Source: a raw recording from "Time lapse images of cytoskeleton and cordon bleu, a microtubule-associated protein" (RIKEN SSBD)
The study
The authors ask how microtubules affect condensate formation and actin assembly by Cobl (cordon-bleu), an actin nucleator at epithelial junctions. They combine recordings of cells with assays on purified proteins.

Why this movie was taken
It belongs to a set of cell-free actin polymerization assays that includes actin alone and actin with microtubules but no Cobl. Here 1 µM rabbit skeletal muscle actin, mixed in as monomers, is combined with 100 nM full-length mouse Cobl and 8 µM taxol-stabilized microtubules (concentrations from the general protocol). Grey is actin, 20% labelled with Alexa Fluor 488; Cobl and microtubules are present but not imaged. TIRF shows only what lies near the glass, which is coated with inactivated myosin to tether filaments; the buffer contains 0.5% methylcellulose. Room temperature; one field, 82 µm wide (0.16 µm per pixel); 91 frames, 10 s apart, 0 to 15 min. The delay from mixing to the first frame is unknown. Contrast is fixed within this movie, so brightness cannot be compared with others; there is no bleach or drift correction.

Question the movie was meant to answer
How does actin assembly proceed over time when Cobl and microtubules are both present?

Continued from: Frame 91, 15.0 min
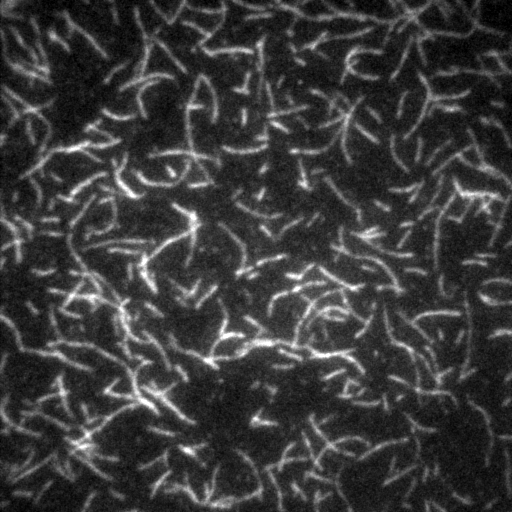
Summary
Purified actin assembled in a crowded, cell-free mix with Cobl and taxol-stabilized microtubules, both unseen. At 0 min the actin was a faint speckled haze without clear long filaments. About five filaments lay at the surface by 2 min, 40 by 4 min, just over 100 by 6 min and 150–170 by 8 min (rough counts). Most appeared already 2–3 µm long within one or two frames, so they probably assembled in solution before landing. Some then elongated slowly, at up to about 0.5 µm per minute, and others not at all. From about 8 min, filaments joined end to end, crossed and packed side by side, and most of these contacts separated again, often within 10–20 s and much faster than actin grows. A few joins lasted for minutes. Weak crowding by methylcellulose probably favours this packing; it bundles actin alone above about 0.2% in other work [PMC2443286]. Meanwhile the network kept filling in: visible filament length rose at a fairly steady rate from 6 to 12 min, then at roughly two thirds of it or less, though overlap hides some filaments. Landing and slow growth both contributed.

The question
This movie answers the question partly. Actin assembles with Cobl and microtubules present: from haze at 0 min, to many mostly short filaments at 9.0 min, to a dense network of bent, connected strands at 15.0 min. Accumulation was slow before 2 min, rapid after 3–4 min and slower after about 12 min. Surface abundance also depends on capture, so this is not a direct polymerization curve. Six movies from the set give context. At 6 min about 110 filaments are visible here and about 100 and 160 in the two replicates with Cobl and microtubules, against about 30 in one movie with microtubules alone and about 35 in each of two with actin alone. Cobl with microtubules therefore seems to hasten the appearance of filaments, although mixing delays are unknown and movies are few. The set has no Cobl-only movie, so whether microtubules help or hinder Cobl stays open. No straight shared tracks appeared, but the microtubules were not imaged.

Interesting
1. Captured filaments grew surprisingly little and unevenly: the one tracked from 0.2 to 4 min stayed near 3 µm, one near the top went from about 3 to 5 µm between 3.3 and 7.3 min and then stopped, and one below centre stayed near 4.5 µm from 8 to 14.7 min. All are below the 1.5–2 µm per minute expected. Slow or absent growth also occurs with actin alone, while held filaments in the two replicates often lengthened by 0.3–0.5 µm per minute, so Cobl need not be the cause; scarce monomer or tethering could be. Adding fresh monomer in a second colour would reveal active ends.

2. The lower-right pair joined and parted repeatedly from 12.2 to 15.0 min, forming a strand of about 24 µm each time, which suggests weak, reversible attraction. Other joins lasted: the upper-edge filament jumped from about 5 to 8–9 µm at 6.7 min, and one near the lower right edge from about 6 to 10 µm at 10.8 min, and both kept the gain, as annealing or a stable overlap would. Loose chains and crossings also form with actin alone, so neither Cobl nor microtubules are required. Varying methylcellulose would test the cause, and two-colour filaments would tell annealing from overlap.

3. The star's crossing point began as a three-armed junction at 10.0 min and stayed in place to 15.0 min while its arms moved and swapped partners. Inactivated myosin could pin it, or a Cobl cluster or microtubule might. I am confident that it persists but unsure why. Labelling Cobl and microtubules, and varying myosin density, would test this.

